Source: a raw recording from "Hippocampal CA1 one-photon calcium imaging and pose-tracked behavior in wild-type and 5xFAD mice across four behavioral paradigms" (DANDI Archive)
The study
The authors imaged dorsal CA1 in freely moving wild-type and 5xFAD (Alzheimer's model) mice in open fields and a contextual fear task, some given saline or MK-801, to ask how cells represent place, movement, objects and context.

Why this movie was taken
It is one of 201 sessions, not chosen for its content. Wild-type male F40, 11 months, explores a round 98 cm arena on day 1 of 3, with no injection that day. A head-mounted miniscope views CA1 through a GRIN lens; GCaMP6s brightens as calcium rises. Left: fluorescence, fixed contrast. Right: local rise above each pixel's 30th percentile in the clip, diffuse background subtracted, black 0 to white +43.6%; field-wide changes show only on the left. The clip covers 59.43 s from 386 s into the session: 178 frames, each averaging 10 raw frames (about 0.34 s), so faster changes are blurred. Pixels 2.49 µm. The video was motion-corrected and lossily compressed (blocky texture); bleaching is uncorrected. The mouse itself is not shown. Scored behaviour: rearing 16.8-19.1 and 19.5-20.1 s; centre zone 44.8-47.2 s; middle zone 22.3-26.4, 43.3-44.8 and 47.2-51.3 s; otherwise by the wall. Speed (2 s means) ranges from 1 to 16 cm/s.

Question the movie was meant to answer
Where and when does CA1 calcium change during free exploration, and does it relate to position, speed or rearing?

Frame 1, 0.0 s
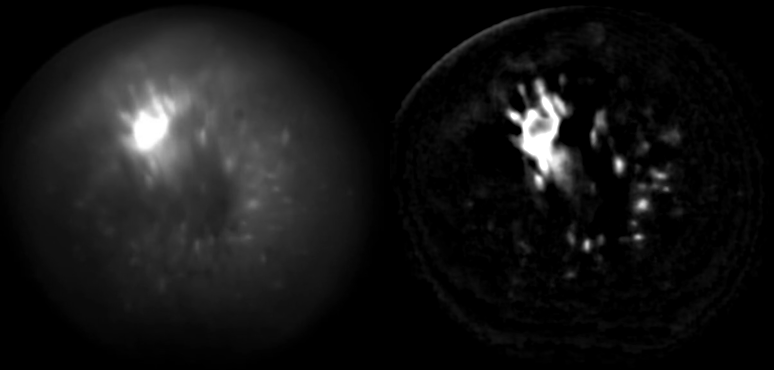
Dorsal CA1 is a thin sheet of pyramidal neurons whose dendrites receive position, movement and context input from CA3 and entorhinal cortex, while local interneurons keep firing sparse. A spike burst opens voltage-gated calcium channels, and GCaMP6s reports the calcium rise, fading over a second or more, so each flash outlasts its spikes. In other recordings, many CA1 cells fire only in particular places, and others vary with speed or behaviour; this session asks whether that holds as a wild-type mouse explores an open arena.

The mouse is near the wall, and activity is sparse and uneven. Small separate spots, about the size of somata blurred by scattering tissue, mark scattered neurons with calcium above their own low level, while most of the field stays quiet. One patch dominates: a core wider than a single soma, with elongated branches radiating from it, has strongly raised calcium. It is probably several neighbouring cells active together. The branches could be processes, but GRIN lenses distort cells away from their axis [PMC12048154], so some may be stretched images of somata. One intensely labelled or unhealthy cell with scattered glow is also possible. The core's raw fluorescence sits at the top of its recorded range, so its paler centre does not mean less calcium; its true level is hidden. One frame cannot tell a transient from lasting elevation.

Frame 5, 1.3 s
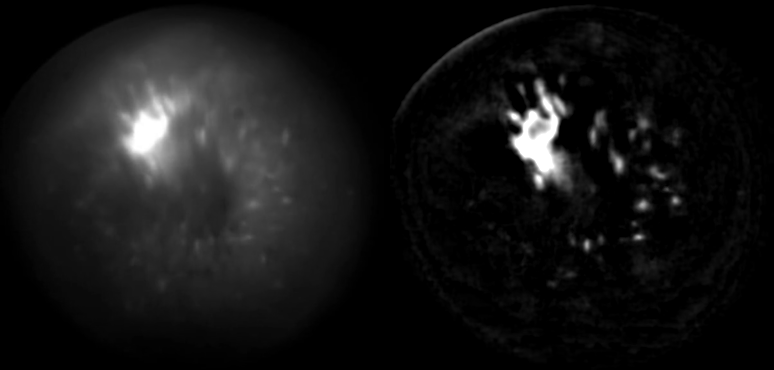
Different CA1 neurons are taking turns: a few start a calcium transient while others finish theirs, as expected when each pyramidal cell fires in brief bursts and then falls silent. On the side of the field away from the bright patch, at least two quiet spots begin to rise at about 1.0 s and are clearly brighter by 1.3 s, so these cells have probably just fired. Several spots active at the start, including the brightest round one nearby, dim gradually over the same second. That fits GCaMP6s releasing calcium slowly after spiking has slowed or stopped, since rise is faster than decay.

The dominant patch is changing unevenly. Its lower flank brightens by about a tenth in raw fluorescence by 1.3 s, its outer lower edge by about a third, and its upper branches dim slightly. Opposite changes in neighbouring parts favour several cells or processes with separate activity over one uniformly glowing cell, though scattered light blurs their borders. The mouse remains by the wall, so nothing yet ties this turnover to place or speed.

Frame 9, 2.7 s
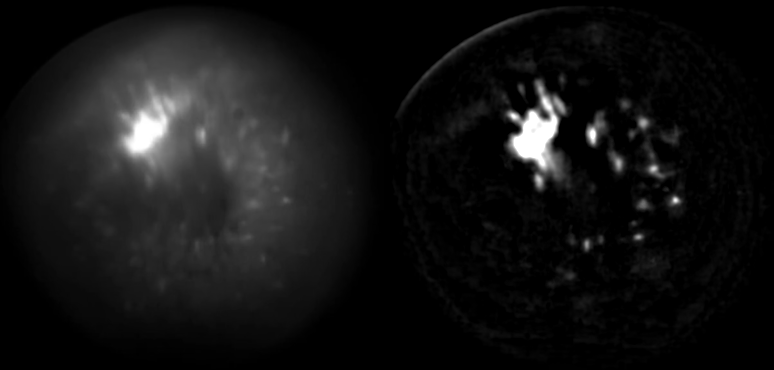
At least three CA1 neurons are building calcium at different rates, so firing is still being handed between individual cells. The cell just beside the bright patch brightens step by step from about 1.7 to 2.7 s, while the dimmer structure touching it does not follow. So long a climb probably reflects repeated spikes or bursts whose calcium adds up faster than GCaMP6s can release it; in other recordings, crossing a place field can drive such trains. Two cells on the far side of the field rise sooner, mostly by 2.0 s, then hold, while a round neighbour keeps fading.

Inside the patch, activity passes from one part to the next: the lower flank falls steadily after peaking at about 1.3 s, while the outer lower edge peaks at about 2.0 s and then begins to dim. The core's paler centre fills in, but its raw fluorescence is still pinned at the top of its range. The subtracted background around it is falling, so this filling says nothing about calcium in the core. The mouse stays by the wall without rearing, so these onsets need neither a zone change nor a rear.

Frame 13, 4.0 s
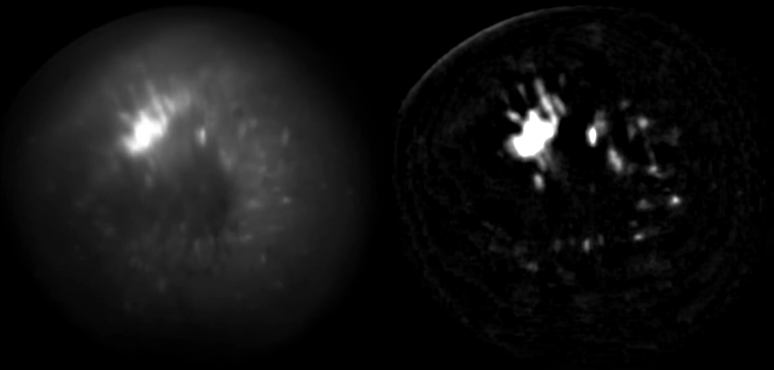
Most of the active CA1 neurons are now clearing calcium, while one is still climbing to its peak and another site joins in. The cell beside the bright patch keeps gaining calcium, more slowly, until about 4.0 s, so its spiking probably continued through most of this climb rather than ending with the first burst. Farther from the patch, a dimmer structure changes shape between 3.0 and 3.4 s: its upper part brightens to match its lower part, and the elongated signal then persists. A second, overlapping neuron starting its own transient is the likeliest reading; calcium rising in a process of the same cell is possible.

Across the far side, several spots fade gradually, including the two that rose by 2.0 s. Within the patch, the lower flank fades quickly, the outer lower edge follows, and the upper branches decline only slowly. These different decay rates again suggest separate cells or processes. The core remains pinned at the top of its range, so its course is hidden. The mouse is still by the wall and not rearing, so neither a zone change nor a rear explains this turnover.

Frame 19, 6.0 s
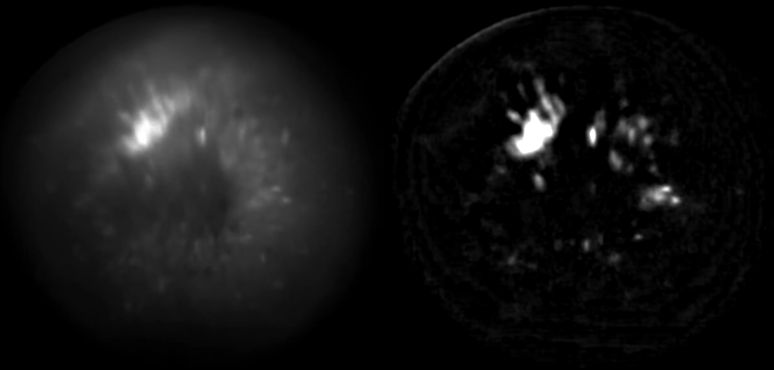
A new local group of CA1 signals switches on beside the far-side round cell, which had been fading. It is absent at 4.4 s, faint at 4.7 s, and climbs to about 5.4 s as a small bright spot with a broader, dimmer streak, then holds to 6.0 s. The roughly one-second climb suggests continued spiking with calcium adding up. Several neighbours may be firing together, or one neuron's soma and process may be lighting up with scattered light. In other work, neighbouring CA1 cells often have unrelated place fields, so closeness alone does not imply a shared code.

A second, weaker group then rises from about 5.7 s, between the two-part structure and the far edge, with at least two spots added by 6.0 s. That earlier structure meanwhile dims, whereas the cell beside the patch stays high. The patch's hazy lower flank and raw glow keep shrinking. The mouse is still by the wall and not rearing, so position within the wall zone or speed could still matter.

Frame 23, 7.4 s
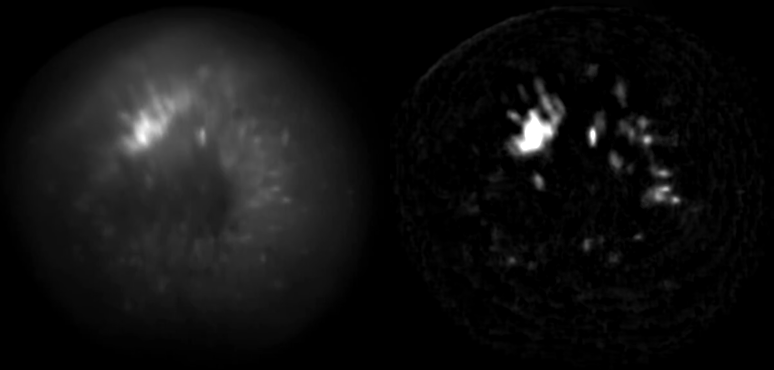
CA1 activity is again passing between neighbouring cells: the far-side group is clearing calcium as a new site beside it fires. This site, between that group and the weaker one, is barely detectable at 6.7 s, clear by 7.1 s and brighter at 7.4 s. The older group's broad haze fades sooner than its compact spots. The haze may come from deeper cells or processes whose activity ended earlier, or simply fall below detection first. Within the weaker group, one round spot strengthens to about 7.1 s while its neighbours dim, so these are probably separate neurons rather than one cell. A faint elongated signal also emerges above them from 6.7 s.

The cell beside the patch has now stayed high for almost 5 s. Repeated spiking is likelier than slow decay alone, although display clipping could hide a decline. The patch's lower flank retreats further. The mouse remains by the wall without rearing, so neither explains these onsets.

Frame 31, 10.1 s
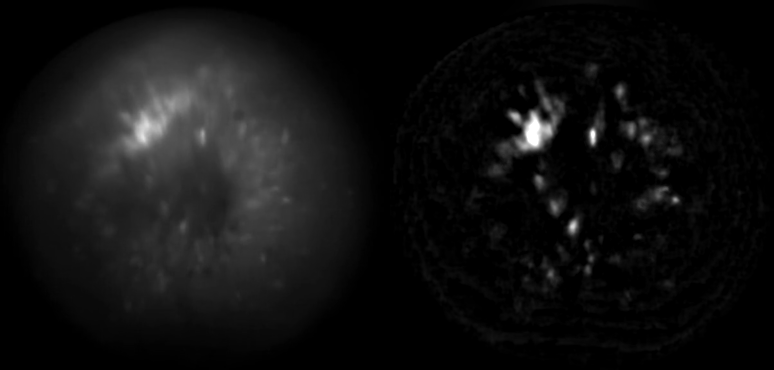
Several separated CA1 sites now switch on almost together, unlike the staggered handovers so far. Between 7.7 and 8.4 s, a broad dim structure, a compact bright spot and a cluster of small spots light up across the previously quiet region below the patch, and haze appears beyond the patch's lower flank. Shared excitatory input or a brief release from inhibition could recruit these cells together. In other recordings, sharp-wave ripples do this mainly during pauses, but here the mouse is speeding up, from a mean of 4 to 9 cm/s across 8 s, so a movement-related drive is the better candidate. A small focus shift is a real alternative, because the raw field also brightens almost everywhere; established spots stay in place, which argues only against sideways movement.

The sites then diverge: the compact spot stays bright past 9 s and dims modestly, whereas the small-spot cluster fades clearly by 10.1 s, suggesting different spiking durations. The older far-side group keeps clearing calcium, and the cell beside the patch stays high. The mouse is still by the wall without rearing, so neither explains the joint onset; the gain in speed could.

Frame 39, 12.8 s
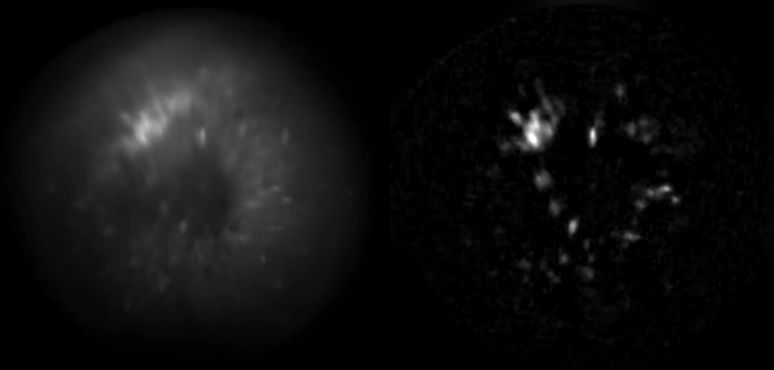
Far-side CA1 neurons start new calcium transients while the cells recruited together earlier recover. In the older far-side group, one spot rises by 10.4 s, then fades after 11.4 s. The elongated signal next to it, dim until then, brightens from 12.4 to 12.8 s. It probably fires again, so this group acts as separate cells rather than one unit. Below them, a new streak emerges around 11.1-11.4 s and persists, perhaps a cell with its process or two close cells.

Just beneath the patch, another site broadens by 10.4 s and then fades, while the compact spot declines more slowly. These different timings favour individual activity, although overall raw brightness also falls, so focus or background change may contribute. As the patch core dims, it separates into a bright lower spot and weaker parts, supporting several sources. The cell beside it remains high after about 10 s, suggesting sustained firing. The mouse is still by the wall without rearing, so neither explains these onsets.

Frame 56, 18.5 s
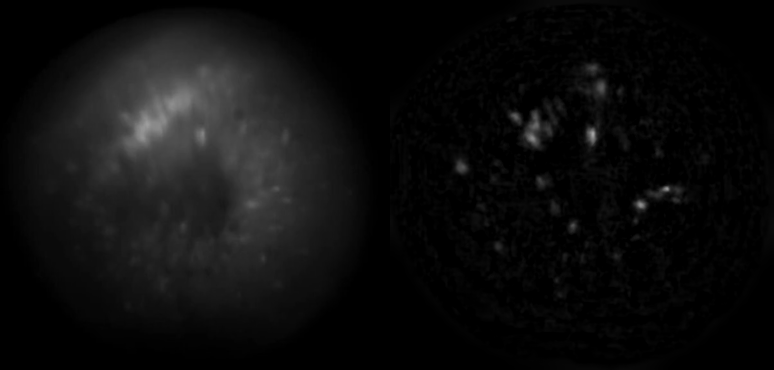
The mouse begins rearing at 16.8 s, and by 18.5 s a few CA1 neurons have started calcium transients while most earlier signals are decaying. An isolated cell on the patch's outer side and a pair of spots beyond the cell beside the patch are clear at 18.5 s but absent or only hazy at 17.5 s. They could respond to rearing, head tilt or location, but a single rear cannot separate these from coincidence, and head motion could shift focus.

Other changes came first. In the older far-side group, the tip spot peaks near 13.8 s and then fades, while its round neighbour rises between 15.4 and 16.5 s, before the rear, confirming separate timing within the group. The cell beside the patch brightens again by 13.8 s, probably from renewed spiking, then declines slowly. The patch's lower flank briefly recovers around 15 s, but its core keeps losing signal, a decline that predates the rear and so is not caused by it.

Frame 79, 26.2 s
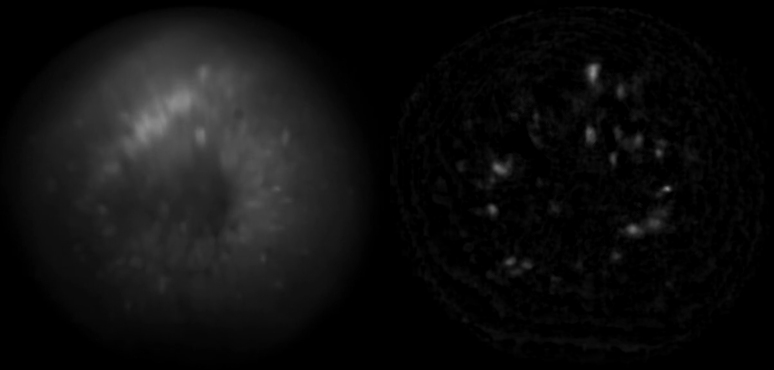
As the mouse leaves the wall for the middle zone at 22.3 s, activity passes to a largely different set of CA1 neurons. A cluster far below the patch is faint at 22.2 s and strong by 23.5 s, when a cell near the one beside the patch and another below the far-side group also appear. A hazier site below the patch's outer side follows by 24.8 s, then dims before the mouse leaves the zone. Staggered, partly transient activity suits place-tuned firing better than a shared zone signal, but one crossing cannot separate place from speed or chance.

Earlier, the far-side tip cell brightens by 19.8 s, around the second rear, but stays bright past 22 s. The cell beside the patch climbs again by 21.2 s, probably from renewed spiking. The outer spot of the pair seen during rearing strengthens at 24.8-26.2 s without a rear, weakening a rear-specific reading. The patch loses nearly all its relative rise while its raw glow remains, suggesting high resting fluorescence from dense or strongly labelled cells.

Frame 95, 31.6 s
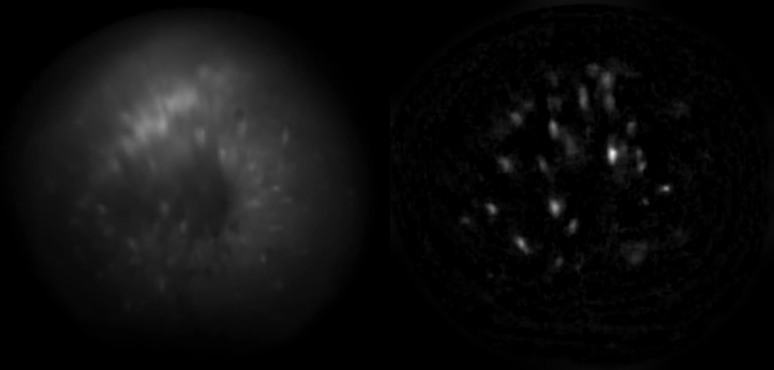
As the mouse returns to the wall at 26.4 s, CA1 activity shifts to another set of neurons, recruited over about two seconds. The far-side pair lit at 26.2 s clears its calcium within about 1-2 s. Two sites in the centre appear faintly by 27.9 s, are strong by 28.9 s and stay lit to 31.6 s, probably through repeated spiking. Both also took part in the joint onset near 8.4 s, again with the mouse by the wall at about 9 cm/s, so these cells may share an input tied to movement or to a revisited stretch of wall; a repeated focus change is possible.

The site below the patch's outer side brightens again at 27.2 s, now by the wall, so its earlier activity was not specific to the middle zone. A cell farther below peaks near 27.9 s, nearly disappears by 30.6 s and fires again by 31.6 s, without a zone change or rear.

Between 30.6 and 31.6 s, one far-side cell brightens sharply, probably from a strong burst. Several elongated signals appear near the patch together; shared input could recruit them, though a small focus shift might also contribute. The mouse is by then almost still, at 1-2 cm/s, so neither new places along a path nor a gain in speed explains this last recruitment well.

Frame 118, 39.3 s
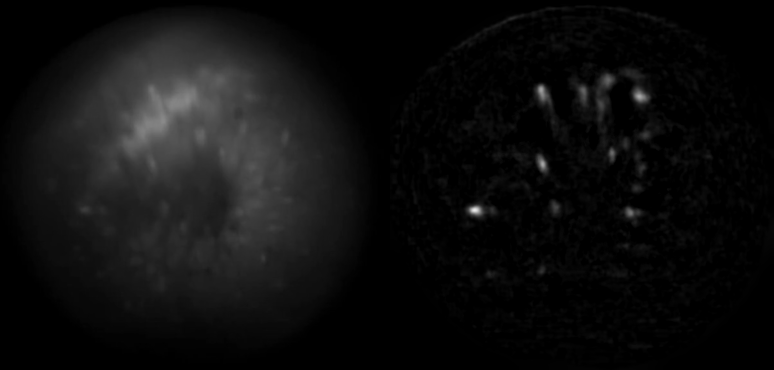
While the mouse stays almost still by the wall, CA1 activity narrows to fewer, longer-lasting cells, probably kept lit by repeated bursts. The elongated cell below the patch brightens sharply by 32.2 s, fades through 36.6 s, then rises again by 37.9 s; such a rebound needs new calcium entry, most simply renewed spiking. Below the patch's outer side, a neighbouring pair separates: one cell strengthens by 35.6 s and stays high, while its partner weakens.

Two far-side cells become clear together by 35.6 s, but the lower soon dims while the upper holds to 39.3 s, so any shared trigger was followed by different firing. The central cells lit since about 28 s slowly clear.

Within the patch, one signal builds from 34.2 to 36.6 s and trails a thin tail, perhaps a soma with its dendrite, although the lens stretches many cells here along the same direction. Its separate timing makes a focus shift a poor sole explanation for the earlier joint brightening there. There is no rear or zone change, and speed averages 1 cm/s until 38 s, so running speed or a path through successive places cannot drive most of this turnover. Head turns, attention or internally generated activity could; in other work, place cells also stay active and change with arousal during immobility [PMC13400744].

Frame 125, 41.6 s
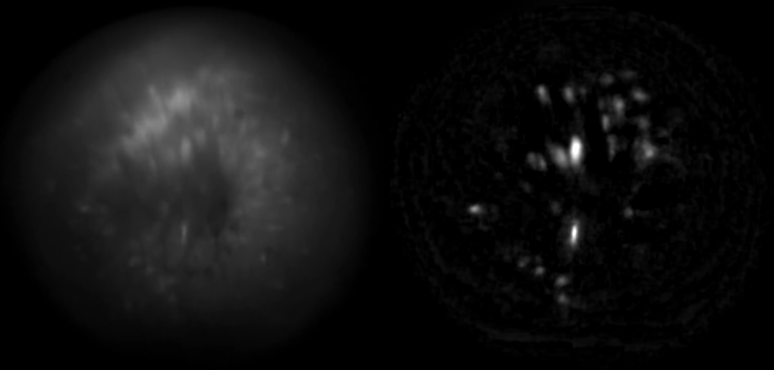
CA1 shifts abruptly from slow calcium clearance to a broad new wave of recruitment just as the mouse breaks into its fastest run of the clip, a mean of 16 cm/s over 40-42 s after standing almost still until 38 s. Until 40.3 s the cells lit earlier mostly fade, including the persistent one below the patch's outer side, while weak signal gathers on the far side from 40.0 s. By 41.0 s a quiet cell below the patch is clearly active, and it is intense by 41.3 s. An elongated cell farther below then climbs from nearly nothing to very bright in about 0.7 s. Both also appear in the raw fluorescence, so these are probably strong bursts.

The first cell's neighbour rises mainly by 41.6 s, as weaker cells appear on the far side and lower down. Onsets spread over about a second suggest a shared rise in excitatory drive with running, or overlapping place fields crossed quickly. A focus shift could add to the weaker spots, but poorly explains the staggered bright ones. The mouse leaves the wall only at 43.3 s, so crossing cannot be the trigger; running can.

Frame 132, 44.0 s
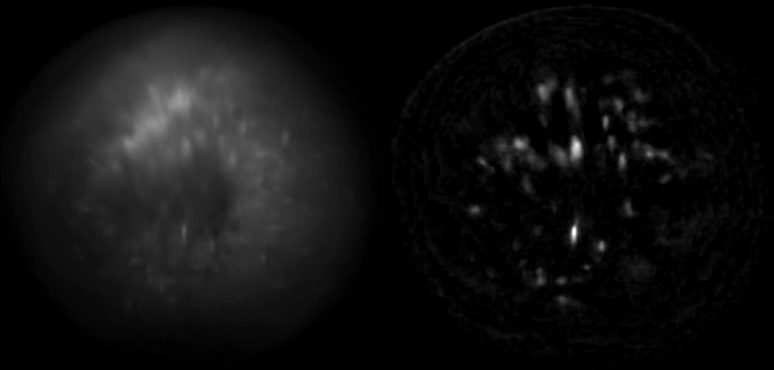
CA1 recruitment continues cell by cell as the mouse moves inward, while the neurons that fired first clear their calcium. The cell below the patch dims steadily after its burst. The elongated cell farther down still looks intense on the clipped relative scale, but its raw fluorescence peaks at about 42.3 s and has fallen by roughly a fifth by 44.0 s, so its spiking has probably slowed or stopped too.

A thin oblique signal on the patch's outer side, perhaps a process, peaks near 42.3 s, as does a far-side cell that then weakens; another far-side cell becomes clear by 43.0 s. These precede the 43.3 s zone crossing. Around and after it, a small cell beside the elongated one appears, and one soma-sized spot emerges by 44.0 s from haze below the patch's outer side. Such staggering fits successive place fields or changing speed better than a shared middle-zone signal.

The haze itself begins by 43.0 s, as the two cells near the patch broaden and the lens-edge outline changes, so a slight focus or head shift may contribute.

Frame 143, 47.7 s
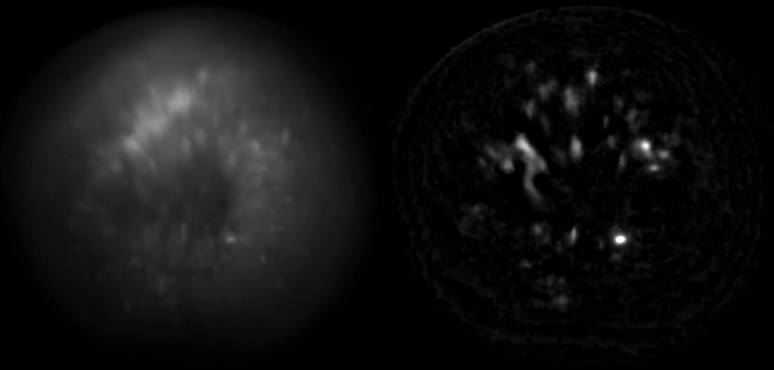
CA1 first quiets as the mouse enters the centre zone at 44.8 s, then recruits a new set of cells near the end of that visit. The elongated cell below the patch keeps clearing calcium, as it has since about 42.6 s, and so does the cell nearer the patch.

Between 46.3 and 47.0 s, a quiet far-side cell fires and becomes intense by 47.7 s; it also brightens in the raw fluorescence, favouring a strong burst. Farther up that side, one cell builds from faint signal and stays bright, while its neighbour peaks near 47.0 s and dims. These onsets come about two seconds after centre entry and before the exit at 47.2 s, fitting local place fields better than a uniform centre signal, though speed remains possible.

The curved band below the patch's outer side, faint by 45.3 s, brightens abruptly between 47.0 and 47.7 s. It is longer than a soma, so it could be processes or several cells. The whole raw field and the lens-edge outline brighten with it, however, so focus or head movement, or diffuse activity in surrounding processes, may explain much of it.

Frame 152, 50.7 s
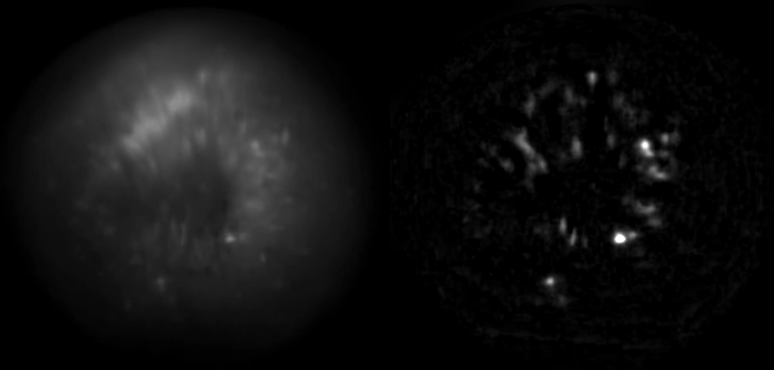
In the middle zone, CA1 adds new cells in steps while one strongly active far-side cell reaches its peak. By 48.3 s an elongated cell in the lower centre joins its already faintly active neighbour, and a third follows by 48.7 s. All three weaken by 50.7 s, suggesting brief bursts. A cell farther below also switches on by 48.3 s, brightens to 49.0 s and then declines slowly; it shows in the raw fluorescence, favouring real firing.

Recruitment then moves to the far side: a broad streak, absent at 49.0 s, appears between the two active groups by 49.7 s, and a small signal emerges beside the intense cell by 50.4 s, either a neighbour or a process. The intense cell's raw fluorescence builds for about two seconds, until 49.0 s, which needs repeated spiking. It then begins to fall, so the unchanging bright spot after that is display clipping over calcium that is already clearing. Staggered onsets within one zone again suit local place fields, with speed still possible.

The curved band retreats as the lens-edge outline weakens, supporting a focus or head-movement contribution.

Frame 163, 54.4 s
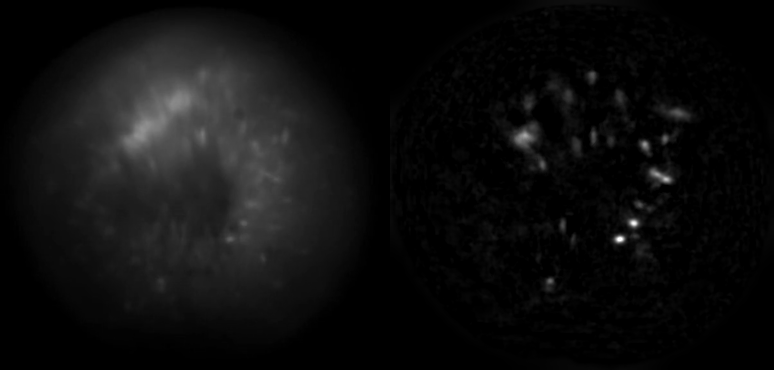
As the mouse returns to the wall at 51.3 s and slows almost to a stop, CA1 again swaps active cells one by one. An oblique far-side signal, already present at 50.7 s, is strong by 51.4 s, and its haze narrows to a thin line by 53.1 s before dimming. Its shape suggests a process, perhaps a dendrite lying in the focal plane, though two adjoining cells could look similar.

Just above the long-lit far-side cell, a neighbour emerges faintly at 52.0 s and climbs to an intense spot by 53.7 s, probably through repeated spiking. The long-lit cell shrinks gradually as its calcium keeps clearing, while the broad streak above the pair and the lowest cell also fade. A diffuse signal nearer the far edge builds from 52.4 s.

At the patch's lower flank, a small spot peaks near 52.0-52.4 s, then dims as the broader signal above it strengthens by 54.4 s, so separate sources are likely. These onsets are spread over about three seconds, while mean speed drops from 8 to 2 cm/s. They could mark place fields near the stopping point or the slowing itself, and the spread fits either better than a single wall signal.

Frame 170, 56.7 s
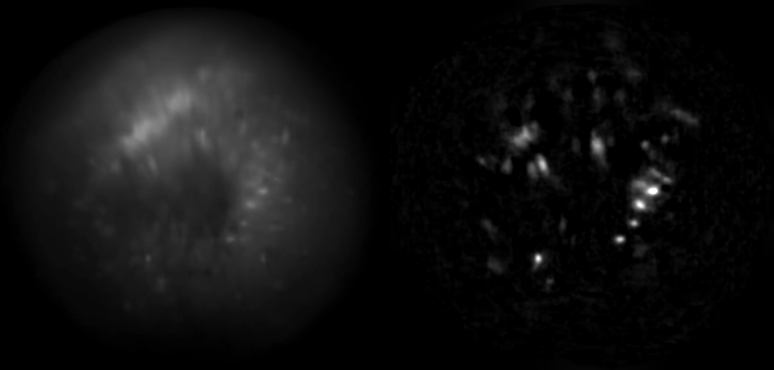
CA1 moves from staggered handovers to a wave that recruits well-separated cells within about a second. The first is a far-side cell just below the oblique process, faint by 55.1 s and intense by 56.7 s; its lower neighbour climbs mainly after 56.1 s. Between 55.7 and 56.1 s, a cell in the lower field switches on, the elongated cell beside the patch brightens, and a pair emerges under the patch's lower flank. One of that pair sits where the small spot dimmed earlier, so that cell has probably fired again.

The brightest newcomers also show in raw fluorescence, which favours real bursts. The mouse is almost still, at 1-2 cm/s by the wall, so running and a rapid pass through overlapping place fields are poor explanations. Shared excitatory drive or release from inhibition could align the cells. In other work, sharp-wave ripples recruit CA1 cells together mainly at rest, but 0.34 s averages cannot identify one. The lens-edge outline appears faintly around 55.7-56.1 s, so a small focus shift may add to the weaker signals, but the patch flank and the two long-lit far-side cells dim meanwhile, arguing against uniform refocusing. With no rear or zone change either, none of the scored behaviours explains the wave.

